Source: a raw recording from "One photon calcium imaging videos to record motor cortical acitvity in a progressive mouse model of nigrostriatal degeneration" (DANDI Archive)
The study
The authors image primary motor cortex (M1) repeatedly in freely moving MitoPark mice, which gradually lose nigrostriatal dopamine neurons, and in control mice, during a reach-to-grasp task.

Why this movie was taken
It is one of many sessions collected at several ages; this is MitoPark mouse ncb2066 at the 20-week age point. It was not chosen for its content and may be uneventful. Viral CaMKII-GCaMP6f in excitatory neurons brightens as calcium rises with firing. The cells are listed as layer 5 corticospinal, seen from the side through a prism GRIN lens with a head-mounted one-photon microscope. Left: fluorescence with out-of-focus glow; any blood vessels look dark. Right: same field, local dF/F with field-wide changes removed, zeroed at each pixel's 25th percentile, about -0.4% (black) to +5.0% (white); active neurons flash as bright spots, but vessel edges can also show with motion or width changes. Recorded at 20 Hz, 7 raw frames averaged per frame (0.35 s); 171 frames, 0 to 59.45 s, an excerpt of a longer session. No motion or bleaching correction; scale not recorded; view may be rotated or mirrored. Reach times are not given.

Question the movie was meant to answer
What does M1 neuronal activity look like at this age in this mouse, where in the field and when do cells become active, and how might this compare with other ages and control mice?

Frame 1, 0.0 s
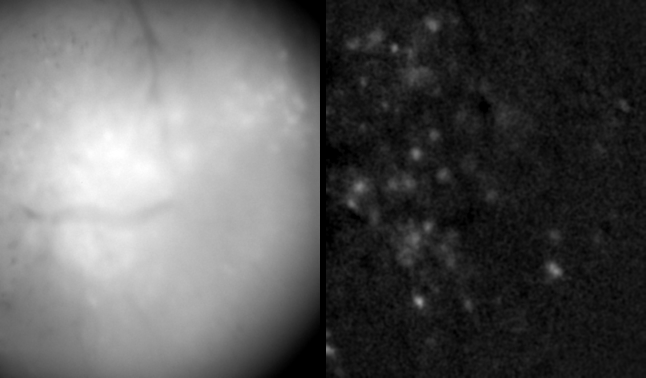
The cells here are excitatory neurons of primary motor cortex, listed as layer 5 corticospinal cells, whose axons carry motor commands to the spinal cord. When such a neuron fires, calcium enters through voltage-gated channels and binds GCaMP6f; the signal rises quickly but decays over several hundred milliseconds, so each 0.35 s frame reports recent firing rather than single spikes. Dopamine from the midbrain normally shapes this output, through the basal ganglia and thalamus and through a sparser direct projection to M1. MitoPark dopamine neurons lose mitochondrial function and degenerate progressively, and by 20 weeks, from other work, the loss is usually substantial. The recording asks how M1 fires in that state.

At the start, the network is sparsely active: perhaps two dozen compact, soma-sized spots stand above their own baselines, mostly modestly. They gather on the side of the field crossed by the transverse vessel, while the opposite side is nearly silent apart from one bright cell or close pair. Hazier patches are probably deeper cells or overlapping neuropil. A cluster of cells near the far edge is bright in raw fluorescence yet barely above baseline, so its brightness probably reflects strong expression or high resting calcium, not current firing. One frame cannot link this to reaching or dopamine loss.

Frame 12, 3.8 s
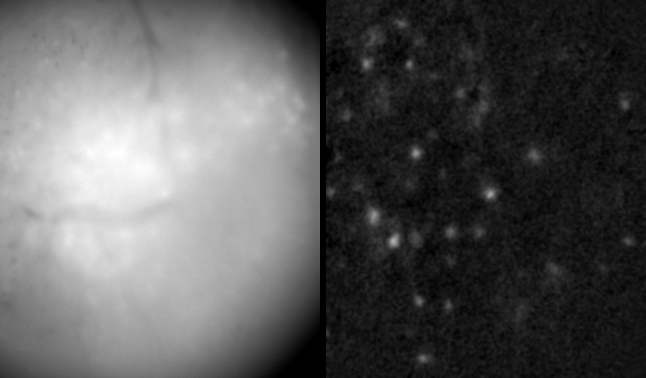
M1 keeps its activity sparse by turning over which neurons fire, rather than recruiting the field together. Just below the transverse vessel, neighbours take turns: a hazy group brightens by 0.7 s, one cell on its flank dominates at 1.4 s, another peaks near 3.1 s, and a different one is bright at 3.8 s. The strongest transient of this interval comes from elsewhere, a compact neuron well above that vessel that is silent until 1.8 s and peaks at 2.8 s. Such brief, separate transients probably reflect short spike bursts driven by differing inputs.

Other cells fire for longer. One above the vessel stays raised, with similar crests near 0.7, 2.1 and 3.5 s, which looks like repeated bursts rather than steady firing. A cell at the vessel's tip flares, dips, then climbs to a peak around 3.1 s, so it probably keeps spiking too. The tip cell also appears in the raw image as a compact spot while the vessels hold still, arguing against motion.

The quieter side joins in briefly, and a cell in the bright far-edge cluster peaks near 2.4 s, so that group is not wholly inactive. Without reach times, movement-related sequences and ongoing activity cannot be separated.

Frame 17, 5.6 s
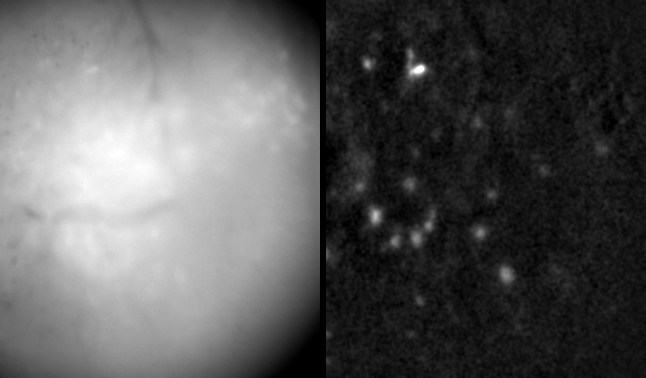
Activity has shifted to a new set of cells in the region far from the quieter side. A compact far-out neuron switches on first, from 3.8 s, and holds near its peak from 4.2 to 5.2 s. As it wanes, a second neuron between it and the descending vessel takes over: it begins faintly at 4.5 s, climbs steeply by 5.2 s and is still very bright at 5.6 s, when it also stands out in the raw fluorescence. A climb over about a second suggests a sustained spike train, with calcium arriving faster than it is cleared, rather than one brief burst. A short branch beside its elongated body brightens too, but crests slightly before the body does. It could be a dendrite carrying calcium from back-propagating spikes, or an overlapping neighbour with its own firing.

Another cell, on the quieter side beyond the transverse vessel's tip, rises from 4.9 s, while the tip cell fades over the same interval, as does one above that vessel. A cell over the vessel's other end stays active, and a streak crossing the vessel may be another process.

The dark mottling in the far-edge cluster probably reflects slight motion, not silenced firing.

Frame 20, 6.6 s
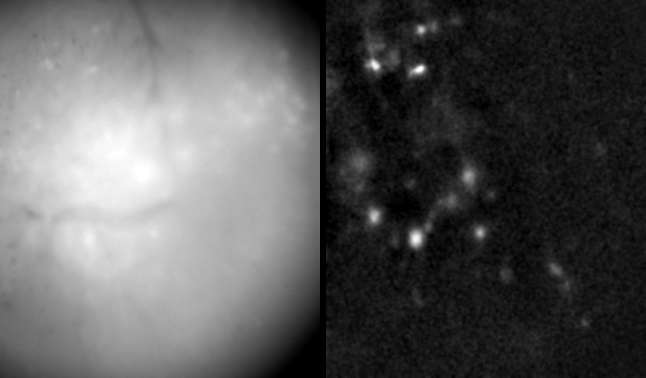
M1 recruits a new, scattered set of neurons almost together, which could reflect shared input, perhaps around a movement, although chance overlap of separate bursts could look the same. Near 6.3 s a cell above the transverse vessel switches on, and one just below it climbs further. In the far-out region a neuron touching the cell that fired at 4.5 s jumps between 6.3 and 6.6 s and becomes one of the brightest, joined at 6.6 s by another nearer the top margin. An elongated pair on the quieter side also appears. The stronger of these cells stand out in raw fluorescence while the vessel stays put, so this is calcium rather than motion.

Between the cells above and below the vessel, the earlier streak now extends diagonally across it. Its near end weakens while the lower cell roughly doubles, so that part is more likely a separate small cell than the lower cell's dendrite; a row of overlapping cells would explain the whole streak.

The neuron between the far-out cells and the descending vessel stays bright but is shrinking back, and its side branch is nearly gone by 6.3 s. Meanwhile the cell that had risen beyond the vessel tip decays, indicating that its burst has ended.

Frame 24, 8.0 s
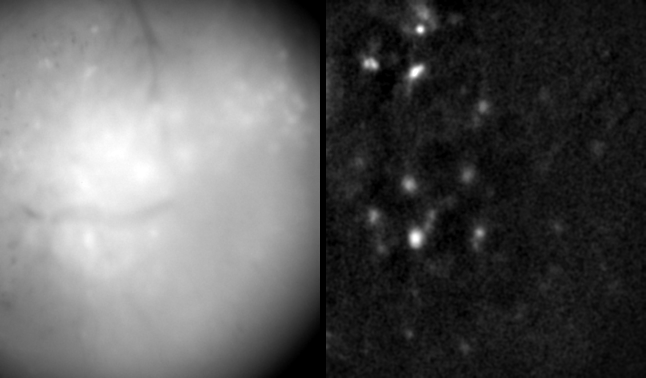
Part of the group recruited near 6.3 s keeps firing while other members drop out, so any shared input started the cells together but did not fix how long each one fires. The far-out members peak first and highest, near 7.0 and 7.3 s, and one falls faster than the other. The neuron just below the transverse vessel stays high throughout, well beyond GCaMP6f's decay, implying continued spiking. Its partner above the vessel slips back only slowly after 7.0 s, while the elongated pair on the quieter side is nearly gone by 8.0 s.

The diagonal streak fades at its far end, leaving a stub beside the still-active lower cell. The stub dips when that cell crests at 7.0 s and rises again at 7.3 s as the cell falls, so it probably belongs to another small neuron.

New firing follows in turn: one cell at the descending vessel's end emerges at 7.3 s and peaks near 7.7 s, then another above the transverse vessel rises sharply by 8.0 s. The elongated neuron between the far-out cells and the descending vessel surges again at 8.0 s, harder than before. Its earlier side branch stays dark, so that branch was probably a neighbour; a fainter process now shows at the opposite pole and could be its dendrite.

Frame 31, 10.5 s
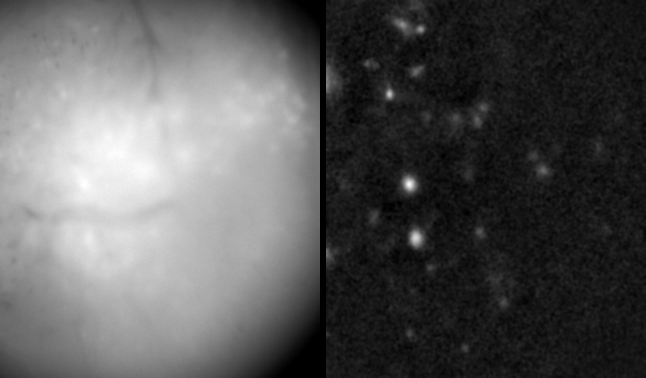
M1's strongest firing narrows to two neighbours with overlapping but staggered bursts. The late-joining neuron above the transverse vessel climbs from 8.0 s to a plateau by about 9 s that it holds to 10.5 s. The one below it tops out near 8.7 s and declines gradually. Both also stand out in raw fluorescence. A plateau, and a decline taking more than two seconds to halve, probably mean continued and then tapering spiking, although slow clearance of a large calcium load could contribute. The stub beside the lower cell fades while that cell is still climbing to its maximum, so the two are probably separate neurons.

The elongated neuron between the far-out cells and the descending vessel peaks near 8.4 s, then dims quickly, losing its faint process as its renewed burst ends. The far-out repeat firer bursts with it and fades alongside. The cell just beneath the vessel tip and the earlier recruit above the vessel fade as well.

Replacements arrive piecemeal: a cell near the descending vessel's lower end by 9.1 s, a pair on the quieter side with one member leading, and a compact neuron rising abruptly from 10.1 to 10.5 s. This staggering suggests separate inputs rather than another shared onset.

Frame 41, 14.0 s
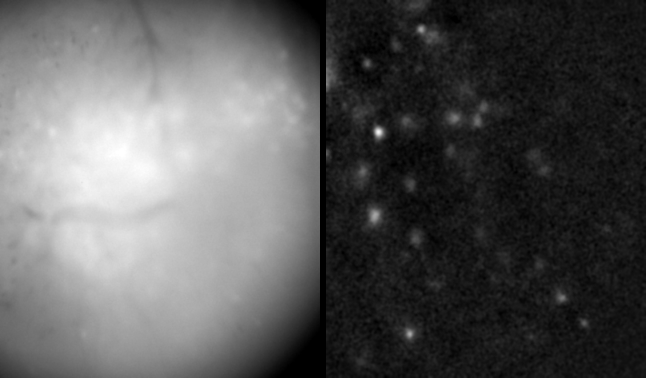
M1 hands its activity from the two long-firing neurons to other cells, so the narrowing at 10.5 s was only temporary. Both neurons, above and below the transverse vessel, dim together over about 3.5 s, each taking more than two seconds to halve. That is slower than typical GCaMP6f clearance, so spiking probably dwindled, perhaps as a shared drive weakened.

The main replacement is a far-out group that fires within about a second of 11.5 s: a neuron cut by the field margin, briefly the brightest anywhere, two compact neurons, one of them the repeat firer of 4.5 and 8.4 s, and the cell near the top margin that had burst at 7.3 s. All four decline by 13 s. Their closeness in time allows a common input without proving one.

Elsewhere, a small group under the vessel tip brightens by 11.2 s and fades by 12.9 s, as does the compact neuron that rose at 10.5 s. A hazy patch and a close pair near the descending vessel's lower end stay active longer, suggesting overlapping or deeper cells. A cell far below the transverse vessel fires by 12.2 s, and another well above it appears at 12.9 s and peaks near 13.6 s, also in raw fluorescence. The cell over the vessel's far end strengthens again, and two quieter-side cells join separately.

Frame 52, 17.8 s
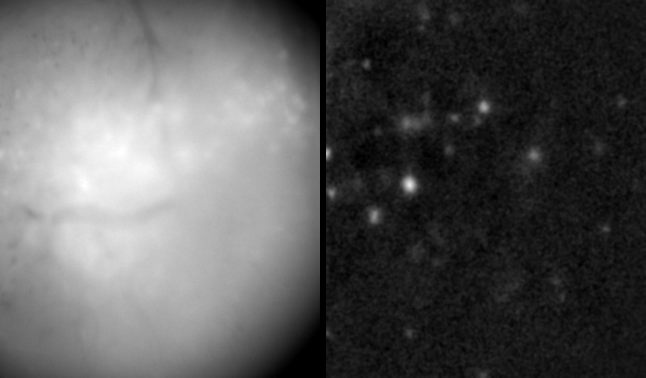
M1 sustains a loosely overlapping group of active cells until about 16.4 s, then much of it quiets while a previously active neuron re-enters. Above the transverse vessel, the same long-firing neuron that had dimmed by 14.0 s stays faint through 16.4 s, jumps by 17.1 s and is at its peak by 17.5-17.8 s, standing out in raw fluorescence too. Its earlier partner below the vessel does not return, so their long overlap did not reflect an obligatory coupling; the renewed drive is probably specific to this cell. The neuron cut by the field margin also starts again at 17.1 s.

Around the descending vessel's lower end, a hazy patch and several compact neighbours stay active together, then mostly weaken, although one neighbour strengthens by 17.8 s. Farther out, the repeat firer of 4.5, 8.4 and 11.9 s bursts again, peaking at 15.0 s, then declines over more than two seconds. Its spacing of three to four seconds looks like a private rhythm of input or excitability. The cell over the transverse vessel's far end fires longest, fading only modestly. The cell far below and those on the quieter side largely subside, one of the latter recovering late. Without reach times, this shift cannot be tied to movement.

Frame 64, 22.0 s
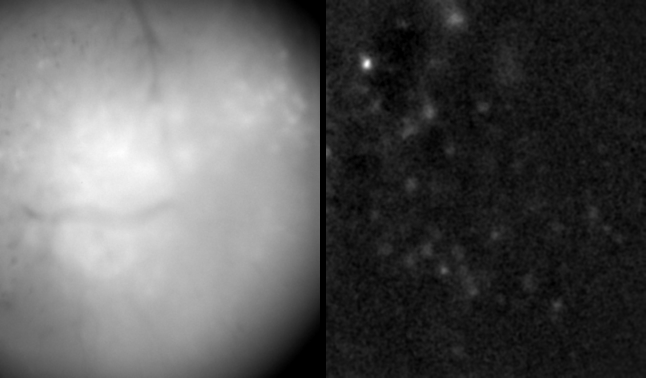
M1 activity thins until one neuron dominates, after a brief phase of broader, staggered recruitment. The re-entered neuron above the transverse vessel dims steadily from about 18.2 s, halving in two seconds, and is faint by 22.0 s. That is on the slow side for these cells and may mean dwindling spiking as well as clearance. The cell over that vessel's far end fades over the same period, and the margin neuron fires weakly until about 20.6 s.

Between 18.5 and 19.9 s, other cells join in turn: an elongated one below the descending vessel's end, two under the transverse vessel, one near the top of the descending vessel, and a shifting set on the quieter side. Most subside by 21.3 s, leaving only weak, scattered cells below the vessel.

Meanwhile, the far-out repeat firer, on the other side of the descending vessel from the quieter field, bursts at 19.6 s, weakens at 20.6 s and is brightest at 21.7 s. With its bursts at 11.9 and 15.0 s, this makes it the most persistently recurring cell so far. Vessel edges show at 20.6 s, so slight tissue movement may contribute to the dip, but not readily to the sustained later rise. That movement might accompany behaviour, but cannot identify a reach.

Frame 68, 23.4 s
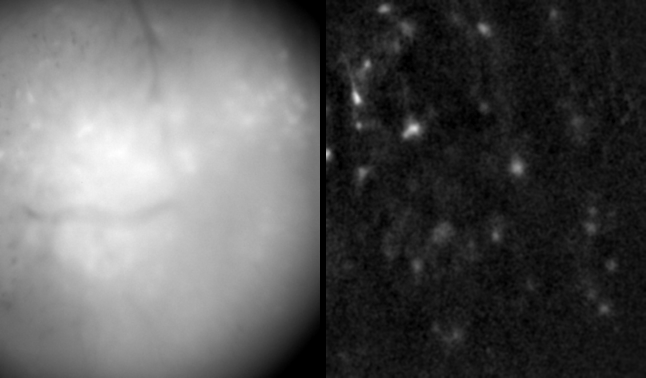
M1 shifts from near-single-cell activity to broad, scattered recruitment within about a second. A shared increase in drive is one explanation, with each cell following at its own pace, though separate bursts could also overlap by chance. The previously dominant compact neuron dims steadily as its burst ends. Between it and the transverse vessel, a hazy arc of cells brightens at 22.4 s, then an elongated signal jumps by 22.7 s. It consists of two touching bodies: the first peaks at 22.7 s and is already fading when the second peaks at 23.4 s, so a pair of neighbours fires in sequence.

A tapered neuron nearby climbs more gradually from 22.7 to 23.4 s, with a thin process extending from one end of its body and brightening in step with it. This looks like a dendrite carrying spike-linked calcium. These cells also emerge in raw fluorescence. The neuron at the field margin resumes firing as well.

The cell at the descending vessel's end peaks early and fades, while one between there and the transverse vessel's tip keeps rising, and several quieter-side cells join. Mottling in the far-edge cluster at 22.7 s shows slight tissue movement, which might accompany behaviour but does not explain these sustained somatic rises.

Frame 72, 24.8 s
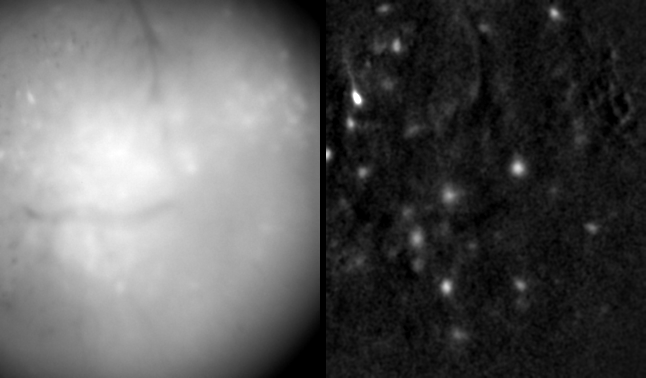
M1's broad recruitment continues, but its members diverge: some neurons keep firing while others stop and their neighbours take over. The tapered neuron brightens until its soma saturates the display, peaking at 24.8 s, and it stands out in raw fluorescence, so it is probably still spiking strongly. Its thin process stays at a roughly constant level while the soma climbs, consistent with a dendrite that loads calcium differently from the soma. The elongated pair nearby fades over the same interval, so their near-joint onset did not bind them to the same firing duration.

Around the transverse vessel, activity passes between neighbours. A hazy group just below it peaks near 23.8 s and fades, while a cell above the vessel and another below it climb to 24.8 s. The lower one is the long-firing neuron of the first 14 s, now returning while its former upper partner stays silent. A compact cell farther below appears at 24.1 s and rises steeply, also in raw fluorescence. The cell beyond the vessel tip climbs to a crest near 24.5 s, while most quieter-side cells subside, except one near the top margin.

The descending vessel's edge and far-edge mottling show slight movement, possibly behavioural, but not large enough to explain these separate somatic rises.

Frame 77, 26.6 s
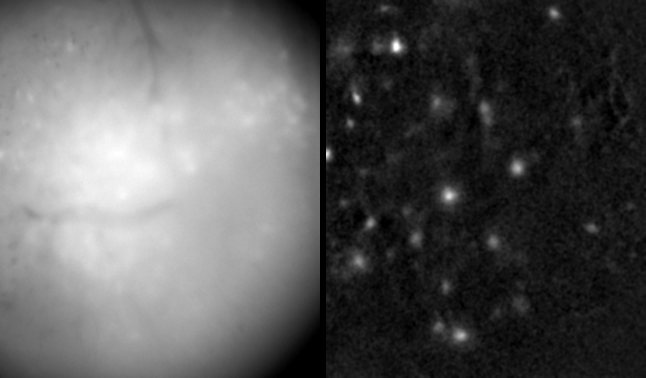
M1's broad recruitment gives way to a staggered relay, with a few neurons firing steadily through it. The cell just above the transverse vessel climbs until about 25.5 s and then holds, longer than GCaMP6f's decay would allow without continued spiking. The cell beyond the vessel tip also persists, and so does the neuron cut by the field margin.

The tapered neuron has been falling since 24.8 s although its soma still looks intense at 25.5 s, and it halves in about 1.4 s, a usual pace for these cells, so its burst may simply have ended. Its thin process does not lead this decline: it holds until about 25.9 s and is faint by 26.6 s, so it outlasts the soma's peak. Farther out, a compact neuron that fired at 11.5 s jumps at 25.5 s and stays bright. Below the transverse vessel, the returning long-firing neuron weakens after 25.5 s, the compact cell that rose at 24.1 s fades, and one farther down strengthens and is joined by a neighbour at 26.2 s.

Between the far-out cells and the descending vessel's lower end, a hazy group flares at 25.9 s and soon weakens, probably deeper cells or neuropil. The elongated signal at that vessel's end and the small spot under the transverse vessel appear only at 26.6 s, so vessel-edge motion remains possible for both.

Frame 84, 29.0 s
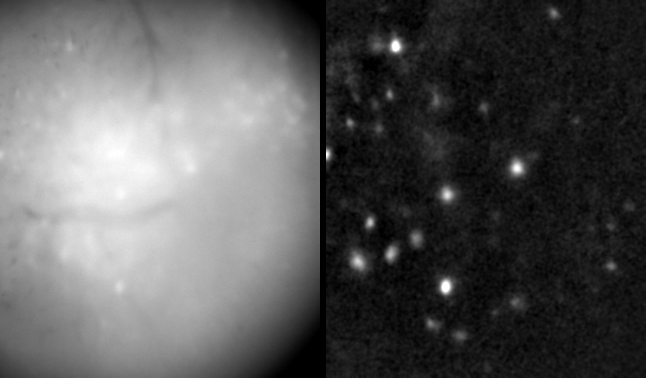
M1 shifts its activity toward cells below the transverse vessel while a few neurons beyond it keep firing. The compact cell farther below, which had faded after its burst at 24.1 s, is weakest near 27.3-27.6 s, then climbs steeply from 28.0 s until its soma saturates the display. It also stands out in raw fluorescence, so this is probably a strong second burst.

Just under the vessel's far end, a neuron climbs smoothly beside a still vessel to a peak near 27.6 s, so it is a calcium signal, and then dims. A thin process accompanies the peak and is lost as the cell declines, resembling a dendrite. A neighbour switches on from 27.3 s, and the long-firing neuron below the vessel crests again near 28.0-28.3 s, a staggered sequence.

The cell above the vessel slowly weakens after 27.6 s, while the one beyond its tip dips and rebounds, so their long firing is not locked together. The far-out compact neuron climbs to its highest level yet, and the margin neuron keeps firing. The tapered neuron fades. In the lowest pair, one cell fades after 26.9 s as its neighbour rises to a peak near 28.3 s, another local handover.

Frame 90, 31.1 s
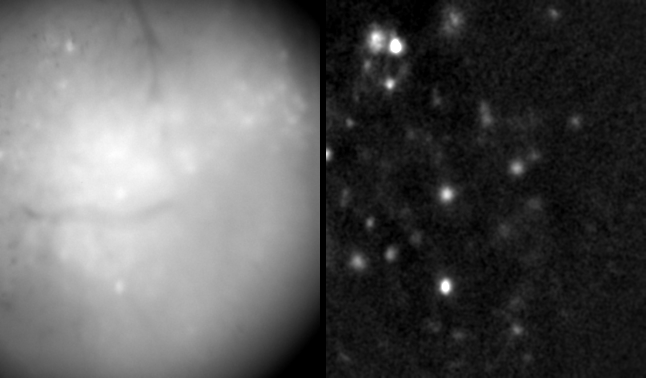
M1 redistributes its firing: the group under the transverse vessel winds down while a local cluster forms around the far-out compact neuron, which stays intense throughout and strengthens to 31.1 s. Its immediate neighbour, faint at 29.0 s, climbs steadily to 31.1 s, and another cell on the vessel-facing side emerges by 30.8 s and brightens sharply, with haze around it. These staggered onsets suggest neighbouring cells receiving related drive, although deeper cells or neuropil probably add to the haze.

The compact cell below the transverse vessel falls to little more than half its peak by 30.4 s and is back at full strength by 31.1 s, so it fires a third burst rather than one sustained train. The cell above the vessel dips to 30.4 s and rebounds with it, as the far-out compact neuron surges. The cell beyond the vessel tip does not: it peaks near 29.4 s and keeps declining, with an adjacent cell rising and falling briefly alongside. Some separated neurons may therefore share input that this cell lacks, though three coinciding rises could be chance.

The neurons nearer the vessel and the lowest pair dim over about two seconds. One far-edge cluster cell fires modestly near 30.4 s. A hazy spot beside the descending vessel is too new to judge.

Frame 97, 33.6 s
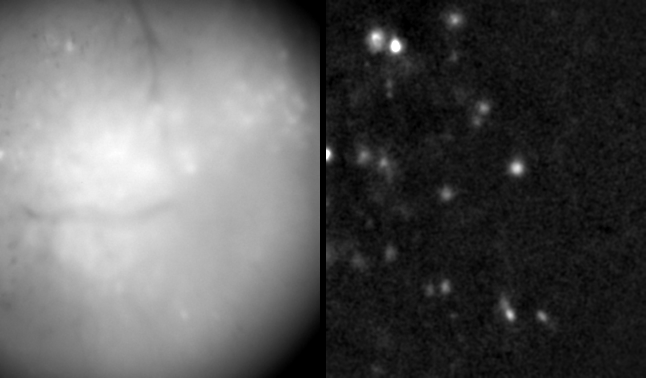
M1 passes activity from the cells around the transverse vessel to new cells on its quieter side, while the margin and far-out neurons keep firing hardest. The compact neuron below the vessel stays saturated until 31.5 s, when a faint thin process briefly extends from it toward the vessel, perhaps a dendrite invaded by back-propagating spikes. The process is nearly lost by 31.8 s, whereas the soma dims over the next two seconds; a small neighbour flickers on around 33.2 s.

The long-firing cell above the vessel also winds down after 31.5 s, while the one beyond the vessel tip climbs from about 32.2 s to a peak near 33 s. Their trends oppose each other again, suggesting separate inputs, though this does not show mutual inhibition.

Well below the tip, one cell appears at 32.2 s and a second, tapered one overtakes it by 33.6 s; both emerge in raw fluorescence. In the far-out cluster, the vessel-facing cell's burst is short, and the repeat firer of the first 22 s gives another brief burst near 31.5 s, but the two brightest neighbours keep firing, so the cluster's members stop independently. The neuron cut by the field margin climbs to rival them. A hazy pair above the vessel brightens only at 33.6 s.

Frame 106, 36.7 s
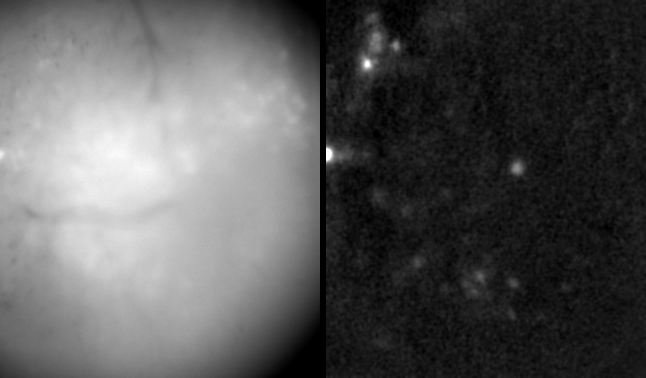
M1 falls back to sparse firing as most of the distributed group winds down, leaving strong activity only far out and at the field margin. The compact neuron of the far-out cluster looks saturated to about 35.0 s but has been falling since 33.2 s, halving in about two seconds, a slow pace suggesting dwindling spikes. Its hazier neighbour weakens as well. The repeat firer close by, last active near 31.5 s, returns at 34.3 s, dips at 35.7 s and climbs until its soma saturates at 36.7 s, two more successive bursts. This again supports independent firing within a local group.

The hazy pair above the transverse vessel was brief, and the long-firing cell there fades almost to baseline. The neuron beyond the vessel tip outlasts it, dimming only modestly, so it probably keeps spiking. The two lower quieter-side cells subside by 35.7 s, replaced by a weak, hazy group nearer the vessel.

The neuron cut by the field margin, active without a clear break since 22.7 s, strengthens to become the brightest cell in the field by 36.7 s. That makes it the longest firer so far. The faint band spreading inward from it could be a process, overlapping neuropil or slight movement.

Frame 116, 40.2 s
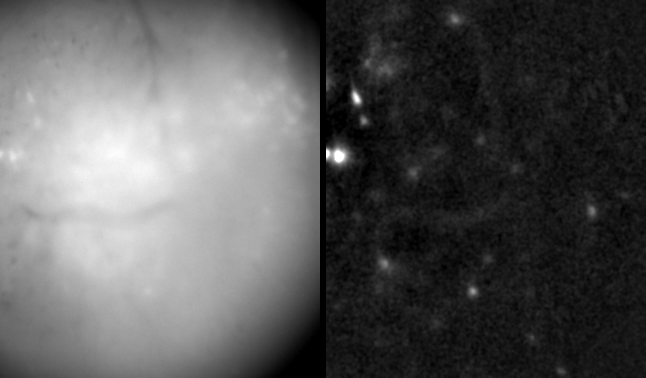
M1 activity shifts toward the field margin, where two adjacent neurons fire strongly in succession while most other cells give only brief bursts. The margin cell peaks near 37.1 s and falls to about half by 40.2 s. Just inward of it, a distinct soma emerges by 37.4 s, weakens at 38.5 s, then climbs until it saturates and overtakes the margin cell by 40.2 s. The band seen at 36.7 s therefore probably came at least partly from this neighbour.

Between this pair and the far-out cluster, the tapered neuron of the 23-26 s recruitment re-enters: it shows a weak first rise at 37.4-37.8 s, is nearly silent by 39.2 s, then fires much harder by 40.2 s, with a short process at one end, probably a dendrite. A small companion joins at 39.5 s; all of these stand out in raw fluorescence.

The cluster's saturated cell winds down from 37.4 s at the usual pace of these signals, leaving only haze, and the cell beyond the vessel tip finally fades. Near the descending vessel's end, a pair fires before a third neighbour; vessel-edge movement at 39.2 s may add to the latter. Below the transverse vessel, one neuron bursts twice, near 37.4 and 39.5 s, while quieter-side cells take turns.

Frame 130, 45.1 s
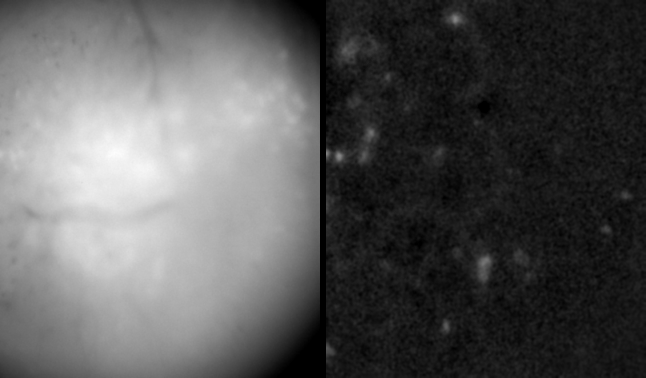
M1 loses its strong drive at the field margin and returns to sparse, weaker firing. The saturated soma beside the margin cell falls from its peak at 40.2 s and is modest by 45.1 s; it takes almost three seconds to halve, about twice as long as is usual here, which suggests dwindling spikes. The margin cell, after more than twenty seconds of activity, also winds down. The tapered neuron fades sooner, and its small companion is nearly gone by 42.0 s. Their near-joint onset therefore did not fix a shared duration.

Inward of the margin pair, a hazy cell appears at 43.4 s and activity spreads to an adjoining body by 45.1 s. The neuron below the transverse vessel strengthens at 40.9 s, when a faint process reaches toward the vessel, then winds down by 44.4 s. An elongated cell or overlapping pair below that vessel fires only at 45.1 s, visible in raw fluorescence too. Quieter-side cells alternate, one with two bursts.

The persistent dark spot at the descending vessel's end probably reflects altered vessel width or position, not neuronal silencing; the brief streak there at 43.4 s is equally ambiguous.

